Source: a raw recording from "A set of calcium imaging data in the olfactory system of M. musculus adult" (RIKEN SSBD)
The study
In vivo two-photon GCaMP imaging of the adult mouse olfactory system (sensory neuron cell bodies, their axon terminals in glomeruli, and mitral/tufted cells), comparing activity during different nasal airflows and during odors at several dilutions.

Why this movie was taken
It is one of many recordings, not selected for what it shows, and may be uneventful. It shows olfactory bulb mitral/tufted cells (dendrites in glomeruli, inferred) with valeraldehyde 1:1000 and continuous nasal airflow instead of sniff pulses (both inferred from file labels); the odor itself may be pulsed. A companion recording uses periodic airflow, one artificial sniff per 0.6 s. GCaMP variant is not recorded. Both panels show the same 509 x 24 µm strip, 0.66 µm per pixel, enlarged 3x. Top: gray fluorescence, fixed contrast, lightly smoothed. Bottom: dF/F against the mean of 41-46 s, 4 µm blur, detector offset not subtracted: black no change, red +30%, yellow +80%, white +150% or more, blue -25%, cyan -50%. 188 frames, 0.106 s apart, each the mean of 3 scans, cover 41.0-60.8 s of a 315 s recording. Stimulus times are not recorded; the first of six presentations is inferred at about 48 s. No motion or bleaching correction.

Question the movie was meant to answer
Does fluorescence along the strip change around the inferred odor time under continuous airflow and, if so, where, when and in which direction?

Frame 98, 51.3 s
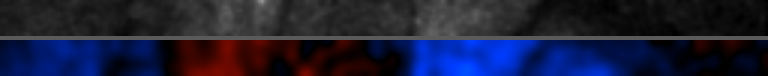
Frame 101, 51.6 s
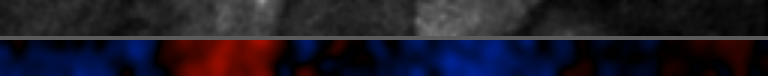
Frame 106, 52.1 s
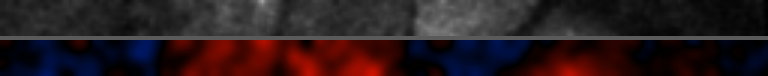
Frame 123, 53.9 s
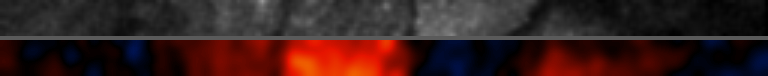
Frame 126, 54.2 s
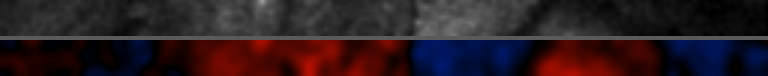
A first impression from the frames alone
A cell-body-sized spot outlasts the excitation, then stays below baseline for about 9 s. Seen: roughly 10-15 µm round bodies become conspicuous in this gap during the response, and one stays raised after its surroundings settle at 50.3 s. From about 51.2 s the same gap is weakly below baseline in most sampled frames to the end, while tissue on both sides is often raised. My notes called the gap near baseline. Inference: a juxtaglomerular cell, such as an external tufted or periglomerular cell, could be excited and then silenced for seconds; lasting local inhibition could then affect the adjoining slow rises. A slight focus or lateral drift across a high-contrast edge is the main alternative.

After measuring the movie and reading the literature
Spot outlasts odor response, then dips about four seconds
In two recordings of one strip of mouse olfactory bulb, a cell-sized spot loses its odor-evoked brightness about 0.2 seconds later than nearly all the tissue around it and then dims for about 2-5 seconds, as most of the strip also does; a claimed nine-second silence of that spot is not there.

The boldest part of the claim fails. The supposed silence of about 9 s is present in 0 of 2 movies: after 54.5 s the body averages -1.5% under continuous airflow, where 12 of 66 same-size control regions are as low or lower, and +3% under periodic airflow. Later odor presentations, the full 315 s, a cell marker and any measure of inhibition were not available, so cause and cell type are untested.

What is seen is a round body about 12 by 9 µm, already visible before the odor and in both movies. Its excitation does outlast its surroundings. Corrected for the following dip, it reaches half-decay at 50.05 s against 49.84-49.87 s in ten regions of the left responder, and at 50.36 s against 50.10-50.12 s in the companion. Only 0 of 66 and 1 of 71 control regions are as late. That is one body, one presentation in each of two movies, and a lag of about two frames. Other regions keep an equal residual fraction (5 of 66 and 10 of 71), and the lower body lags as well, only 0.06 s ahead of the spot in the companion. Slower indicator or calcium clearance would explain this as well as longer firing.

The dip is real but shared and short. The spot falls to -26% and -36% in the two movies, the lower body to -26% and -48%; 48 of 66 and 50 of 71 control regions fall below -15%. The spot's dip lasts about 3.6-3.8 s under continuous and 2.3-2.7 s under periodic airflow, or up to 4.7 s if a detector offset is assumed. Registration changes it from -25.3% to -24.5%. Against a wholly ordinary reading, only 3 of 66 control regions in the main movie stay low as long; in the companion 35 of 71 do.

The late blue is on the left flank, -5 to -7%, while the right flank is +1 to +3%: the opposite-edge pattern named beforehand as a refutation. A 0.3-0.5 µm local shift removes part, not all, of it, and other edges move less, so a small local change remains possible. Blur, the short baseline and raised neighbours exaggerate the impression.

The nearest opened work, PMC6597857, already shows that neighbouring bulb cells differ in response duration; PMC3578271 describes inhibited juxtaglomerular cells. What remains is the timing of one body in one field. The source paper could not be found in the open collection.

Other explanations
1. A juxtaglomerular cell silenced about 9 s and shaping its neighbours: about 3%. For: raised tissue beside it. Against: deficit in 0 of 2 movies; late correlations with neighbours +0.05 and +0.32, no inverse relation. Inhibition itself is untested.
2. Motion or focus explains the whole sequence: about 3%. Against: dip persists after registration and most other edges move little outside the response. Focus change was not independently measured.
3. The dip in the spot is neuropil contamination: about 15%. For: spot-left correlation 0.65 from 51.2 s. Against: in main it is deeper and longer than left, and deeper than the adjoining gap columns (-26% vs -13%).
4. Slower calcium or indicator clearance in a compact body, not longer firing: a form of the best explanation, about even odds within it; consistent with the lower body also lagging.
5. A real change of a few percent in a process on the left flank (main only): about 15%, overlapping the best explanation; inseparable from a 0.3-0.5 µm shift at about 2 µm native pixels.

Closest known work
PMC6597857 (nearest; opened by passages): in vivo two-photon of M/T and juxtaglomerular cells with artificial inhalation; durations vary, even between sister tufted cells, and suppression is sparse. Same: neighbouring elements differ in response duration. Differs: single-inhalation averages; no post-odor dip of seconds in the passages read.
PMC3578271 (opened by passages): juxtaglomerular cells, 85% ON, 12% INHIBITED, 3% OFF, mostly within 20 µm of the glomerular border. Same: cell-sized responder beside a glomerulus. Differs: inhibited cells are suppressed during odor and rapidly resume firing.
PMC8059884 (opened by passages): M/T suppression nearly always accompanied by glutamate suppression; some increases return slowly after offset. Differs: glomerular glutamate, no compact body.
PMC4585128 (abstract only): habituation after a 30 s odor, not a baseline dip.
PMC3607817: not available.
Left as new: only the timing of one body's late decay and shared dip in this field.

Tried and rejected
Duplicate frames and clipping: none that matter. Registration: does not remove the dip, partly removes the left-flank deficit. Flank profile, colour counts, correlations. Control ROIs and detector-offset sensitivity. Threshold durations depend on pre-odor noise, and the scan starts at 50.5 s.
Averaging and display: frames average 3 scans over 0.106 s and within-scan skew is at most about 0.035 s, so a 0.2 s lag, about two frames, is not explained by scan order, but its exact size is coarse. Smoothing mixes the body with neighbours, which would blur a difference rather than create the latest decay in the strip. The 41-46 s baseline, 4 µm blur and excerpting can create or exaggerate the 'long deficit'; excerpting prevents a drift check. Lossy display encoding was not tested. Positive control: the same measures find the -49% dip of the bright glomerulus.

